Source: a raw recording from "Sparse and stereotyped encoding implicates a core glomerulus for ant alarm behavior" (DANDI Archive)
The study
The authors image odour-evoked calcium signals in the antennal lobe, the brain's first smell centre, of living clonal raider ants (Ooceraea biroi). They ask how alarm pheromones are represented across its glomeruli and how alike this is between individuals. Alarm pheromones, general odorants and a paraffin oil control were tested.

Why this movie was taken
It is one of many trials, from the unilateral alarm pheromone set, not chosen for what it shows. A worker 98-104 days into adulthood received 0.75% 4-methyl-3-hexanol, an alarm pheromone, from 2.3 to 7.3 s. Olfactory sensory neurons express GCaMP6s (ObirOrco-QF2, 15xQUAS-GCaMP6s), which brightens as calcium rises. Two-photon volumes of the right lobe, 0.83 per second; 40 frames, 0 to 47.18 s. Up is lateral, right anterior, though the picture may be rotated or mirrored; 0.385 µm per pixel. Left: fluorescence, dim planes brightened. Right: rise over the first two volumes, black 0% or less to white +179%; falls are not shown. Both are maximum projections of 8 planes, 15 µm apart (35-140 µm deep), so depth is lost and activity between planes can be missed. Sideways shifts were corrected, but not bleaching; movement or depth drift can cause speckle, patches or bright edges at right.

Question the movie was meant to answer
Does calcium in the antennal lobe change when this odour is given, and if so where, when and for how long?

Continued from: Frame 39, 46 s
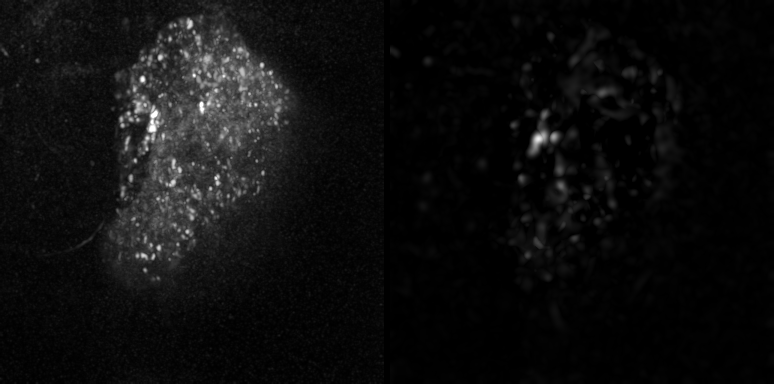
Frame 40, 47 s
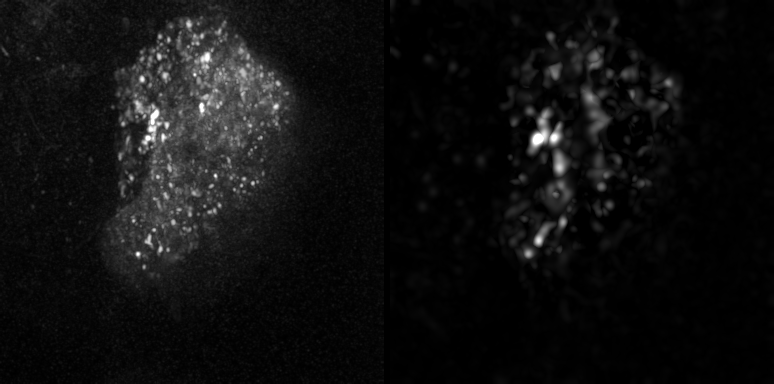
The recording ends with the lobe back in its high-signal state, nearly 40 s after the odour ended, and the same tissue re-entering the imaged planes remains the likeliest reason. Within one volume the posterior patch regains its brightest part, its neighbour regrows a spur, the mid-lobe wedge refills, the dark-centred disc re-forms with a small spot in its centre, and the medial spots and lateral mottling return. The fibre posteromedial to the lobe disappears again and the lobe looks smoother without brightening overall, which sensory firing would not explain. The thin lateral ring seen at 46 s is gone, so it was probably a shifted boundary, as suggested.

Repeated spontaneous bursts in the sensory neurons remain possible but would not move that fibre. The anteromedial patch stays dark in this high-signal state, as at 42 and 45 s, so its rise at 8-13 s was not part of these swings and is the trial's probable response to 4-methyl-3-hexanol. Its amplitude and exact duration are insecure because the tissue was moving. Further weak or brief input could be hidden by the movement or lie between planes.

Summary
Olfactory sensory neurons in the ant's antenna detect odour and send axons to glomeruli in the antennal lobe, where spikes admit calcium and GCaMP6s reports this input. At 0 s, resting fluorescence outlined the terminals and a ring-like, possibly glomerular, structure. Small rises appeared around odour onset and a few compact spots persisted during the pulse. At 8 s, just after it ended, a glomerulus-sized patch rose at the anteromedial margin, weakened, returned at 13 s and was nearly gone by 15 s. Most other sites followed the tissue: the lobe alternated irregularly between low apparent signal (15, 23, 27-28, 41, 46 s) and high (21-22, 24-25, 34-35, 38-40, 42, 45, 47 s). The posterior patch, its neighbour, the mid-lobe wedge and a dark-centred disc repeatedly returned in place, while a fibre outside the lobe often faded and reappeared and the dense axon cluster changed width. The anterior ring slowly lost nearly all its contrast, a sign of drift. Shifting tissue explains these linked changes better than repeated sensory firing.

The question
Calcium probably rose in one place, the anteromedial patch, from about 8 to 13 s. It reached roughly 37% at 8 s, sank to 16% at 12 s, was 31% at 13 s and 3% by 15 s. Three things favour input over movement: it did not follow the lobe's later swings, apart from a weaker diffuse rise at 24 s; a patch of the same shape rose there at about 7-13 s in a repeat trial of this ant with the same odour; and in another ant the strongest rise was in the same part of the lobe. Isopropanol in this ant gave only a weak, lasting spot there. Such a late start is usual: companion work used the first five volumes as baseline and volumes 9-14 as the peak (PMC11265976). I am moderately confident, because the repeat trial drifted too, the abrupt end suggests movement, and no paraffin oil trial was compared. The posterior, mid-lobe and medial sites rose by 2-4 s, but similar or stronger rises recurred there without odour, so they are not secure. Weak, brief or between-plane responses elsewhere remain possible.

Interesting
First, the lobe revisits similar configurations at irregular intervals, with frequent swings after 41 s. The posterior patch follows this position closely, so lasting displacement beside the dense axon cluster explains its plateau better than prolonged calcium. Muscle activity or haemolymph pumping could move the lobe, perhaps as part of alarm arousal. I am fairly confident of movement but not of its cause, and the baseline is too short to link it to odour. Faster imaging with a calcium-insensitive marker, body-movement video and paraffin oil trials would test this.

Second, the disc has a dark centre, and the ring at 0 s has a bright rim. Sensory terminals may concentrate around a glomerulus's edge, leaving its core to other neurites. I have low to moderate confidence, because displacement and projection could create these outlines. Finely spaced stacks with synaptic and projection-neuron labels would show the arrangement.

Third, the probable response peaks after the odour valve has closed. Slow odour delivery, odour lingering at the antenna and the lag of GCaMP6s could each contribute, and I cannot separate them. Measuring odour at the antenna, or recording spikes, would show how long the neurons actually fire.

